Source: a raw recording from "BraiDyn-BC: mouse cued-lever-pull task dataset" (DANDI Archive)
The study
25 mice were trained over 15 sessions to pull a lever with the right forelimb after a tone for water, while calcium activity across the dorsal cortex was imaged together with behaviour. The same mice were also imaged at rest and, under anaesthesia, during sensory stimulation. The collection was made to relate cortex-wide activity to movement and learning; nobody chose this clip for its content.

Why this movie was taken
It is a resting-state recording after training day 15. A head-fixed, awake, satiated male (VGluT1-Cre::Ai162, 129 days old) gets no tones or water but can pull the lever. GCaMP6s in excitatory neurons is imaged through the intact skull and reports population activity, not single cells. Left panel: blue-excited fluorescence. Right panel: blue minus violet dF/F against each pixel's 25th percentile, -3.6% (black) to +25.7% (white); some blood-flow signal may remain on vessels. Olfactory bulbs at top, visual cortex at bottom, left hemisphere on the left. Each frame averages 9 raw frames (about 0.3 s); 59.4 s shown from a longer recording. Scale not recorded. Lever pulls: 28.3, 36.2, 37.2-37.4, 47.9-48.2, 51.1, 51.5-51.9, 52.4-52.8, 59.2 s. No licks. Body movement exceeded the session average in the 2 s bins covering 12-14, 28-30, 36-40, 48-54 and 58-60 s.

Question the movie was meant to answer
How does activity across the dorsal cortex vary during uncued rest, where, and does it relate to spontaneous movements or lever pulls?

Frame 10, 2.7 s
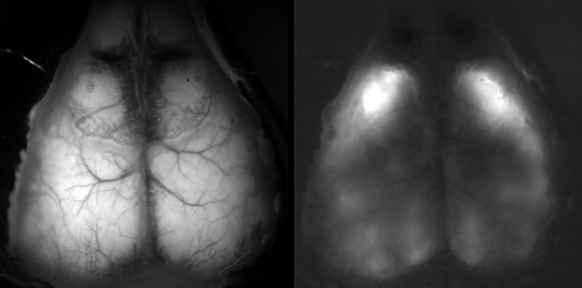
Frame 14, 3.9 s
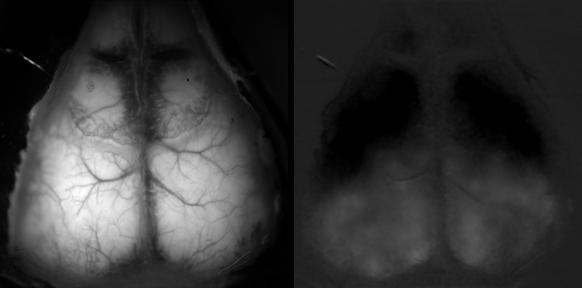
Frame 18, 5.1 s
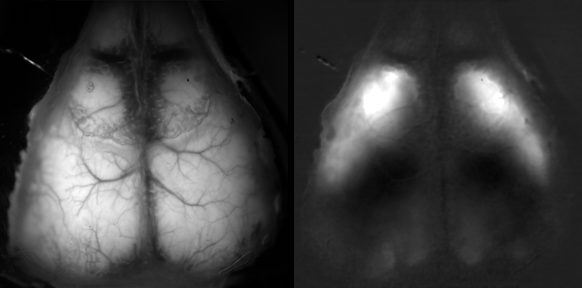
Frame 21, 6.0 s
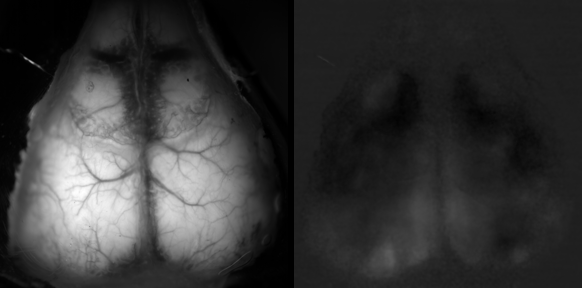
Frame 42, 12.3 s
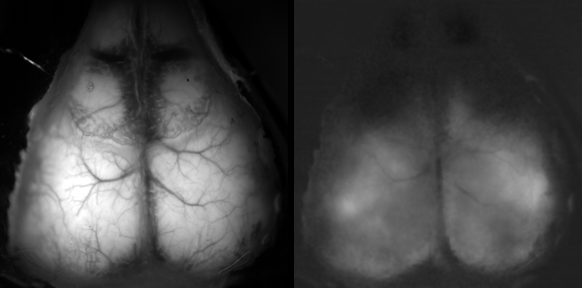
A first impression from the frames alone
Large, fast, bilaterally matched frontolateral bursts during stillness: normal network events, or spike-wave or interictal-like discharges?. Seen: the same paired territory reaches the top of the display range at 2.7, 5.1, 24.0 and 57.3 s, often gaining most of its signal within one 0.3 s frame. It is nearly mirror-symmetric, and core and margin decay at the same rate. The strong bursts fall in bins without pulls or above-average movement; the only rebound inside a movement bin (49.8-50.1 s) is weak. Established: some GCaMP6 lines show large, brief, bilateral anterolateral events [PMC5604087], and rodent absence-type spike-wave discharges and spindles involve perioral somatosensory and frontal cortex during immobility. Inference: one frame could hide a packet of 5-12 Hz discharge smoothed by GCaMP6s, and the 3 s episode at 41.7-44.7 s with several crests would suit a longer train. Graded sizes also fit ordinary resting motifs. If pathological, the events would contaminate resting-state analyses of this genotype.

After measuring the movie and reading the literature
Brief paired frontal bursts in a resting mouse
In one minute of rest, the front-outer cortex of both hemispheres of one mouse flashed together six times for about half a second; brief flashes also occur in the five other clips opened (three mice in all), but what causes them, including whether they are normal or seizure-like, could not be tested without electrical or face recordings.

The decisive tests, field potential and face video at full frame rate, could not be run, so the nature of these events is untested.

What is seen: in one minute of rest, the frontolateral cortex and the outer strip behind it lit up in both hemispheres six times. Four strong flashes reach 16-19% dF/F, mostly within one 0.3 s frame, and last about 0.6 s; two are half that size. All six spare posterior cortex. The count stays at six with four other ROIs. The flashes are in the uncorrected image, without image shift or duplicate frames, so averaging or subtraction did not create them. Averaging does set their apparent width and hides any ripple, and one minute of ten may not be typical.

Two parts of the claim weaken. Left-right matching is as strong in all 6 clips. The link to stillness is not significant (P=0.13 and 0.26), although none of the 8 pulls produces a comparable burst.

Are the bursts pathological? The evidence is split. For: they resemble the interictal-like events of some GCaMP6 lines in place, symmetry, size and rate, and in this clip they look stepped in size. Their maps are almost identical (median correlation 0.97), whereas brief events in the four other testable clips vary more (0.63-0.77). Against: brief large events occur in 5 of 5 other clips, with variable extent, including 23 in the same mouse on day 3, none of them frontolateral-restricted. No clip shows a significant size gap (P=0.26 here), though power is low. Slower, lower rises use nearly the same territory (0.87-0.94). Repetition alone cannot clear the line, since all three mice share the genotype.

A quiet-wake burst is my leading reading, but one expected sign failed: only 1 of 6 events starts from a frontolateral trough. Four of six are followed by a dip, which suits either reading.

The source authors considered this very concern and state that aberrant short, large activity was absent, citing Fig. S2, which I could not see. The nearest paper I opened is PMC5604087. What remains new is small: similar-looking bursts in one clip of a VGluT1-Cre::Ai162 mouse, for which I found no Ai162-specific report.

I commit to ordinary quiet-state bursts at 58%, interictal-like events 22%, unseen orofacial movement 14%, spike-wave 5%, artefact 1%. Spike-wave is little supported by isolated peaks and by a plateau with wandering hot spots, but a 5-12 Hz ripple is invisible here. The 30 Hz data over 10 min with face video is the next test; field potential would decide.

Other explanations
1. Interictal-like events of GCaMP6 transgenic mice, about 22%. For: anterolateral, bilateral, brief, >10% dF/F, about 0.1 Hz, shortest interval 1.2 s (compatible with the 0.5-1 s refractory period in PMC5604087), and a stereotyped map in 6 of 6 events. Against: no significant size gap in 6 of 6 clips; variable maps in 4 of 4 other testable clips; the source authors report no aberrant activity, a figure I could not see. Repetition in three mice does not exonerate the line, because all share the genotype. Width cannot decide (0.3 s averaging, GCaMP6s). Field potential test: cannot be run.

2. Unrecorded jaw, tongue or whisker movement, about 14%. For: the territory (inference) and movement given only in 2 s means. Against: no licks or pulls at 6 of 6 events; 0 of 8 pulls gives a comparable burst. Face-video test: cannot be run here.

3. Spike-wave packets, about 5%. For: territory and stillness, the latter not significant. Against: isolated single peaks; the 3 s plateau is lower than the four strong bursts with wandering hot spots. A 5-12 Hz ripple is above the 1.7 Hz Nyquist limit, so it is neither found nor excluded.

4. Artefact, about 1%: contradicted by checks.

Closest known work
- PMC5604087 (opened), nearest. Same: antero-lateral somatosensory, motor and frontal cortex; nearly always bilaterally symmetric; brief; >10% dF/F; >0.1 Hz; stereotyped within a recording. Different: mainly Emx1-Cre with Ai93, confirmed by LFP, with a distinct prominence-width cluster; Slc17a7;Camk2a-tTA;Ai93 1/5 mice, Slc17a7-Cre;Ai95 0/7. Ai162 did not turn up in the passages searched. What is left as new: only that similar-looking bursts occur in one minute of one VGluT1-Cre::Ai162 mouse, of unproven nature.
- PMC12307678 (opened): same dataset; states aberrant events absent.
- PMC5328594 (opened, passages): spontaneous wide-field activity motifs in awake mice; does not address these bursts as far as read.
- PMC6476345 (opened, passages): synchronised UP/DOWN activity in quiet waking; rat electrophysiology.
- PMC5550430, PMC9722264 (not opened; search openings): drug-induced interictal events; slow-wave-like states.
- PMC6086366: not in the open collection.

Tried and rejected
- Duplicate frames, image motion, off-brain light, subtraction artefact: rejected.
- Circular ROI: four alternative ROIs give the same 6 events.
- Stillness locking: not significant (P=0.13, 0.26).
- Stepped sizes: visible in the main clip, but gap test P=0.26 with 8 brief peaks.
- Trough-to-burst: fails in 5 of 6 events.
- Uniqueness to this mouse or state: brief events occur in 5/5 other clips, but the uniform map does not.
- Projection, averaging, excerpting: wide-field sums depth and scattered light, so layer and fine extent are unknown. Averaging 9 raw frames cannot create a paired flash but sets the width, hides ripple and lag, and makes amplitude depend on frame phase. The excerpt is 59.4 s of 10 min, so rate, size distribution and link to rest may not represent the session.
- Not testable: field potential, 5-12 Hz ripple, hemispheric lag, face movement, violet channel alone.
- Searches found no Ai162-specific report.

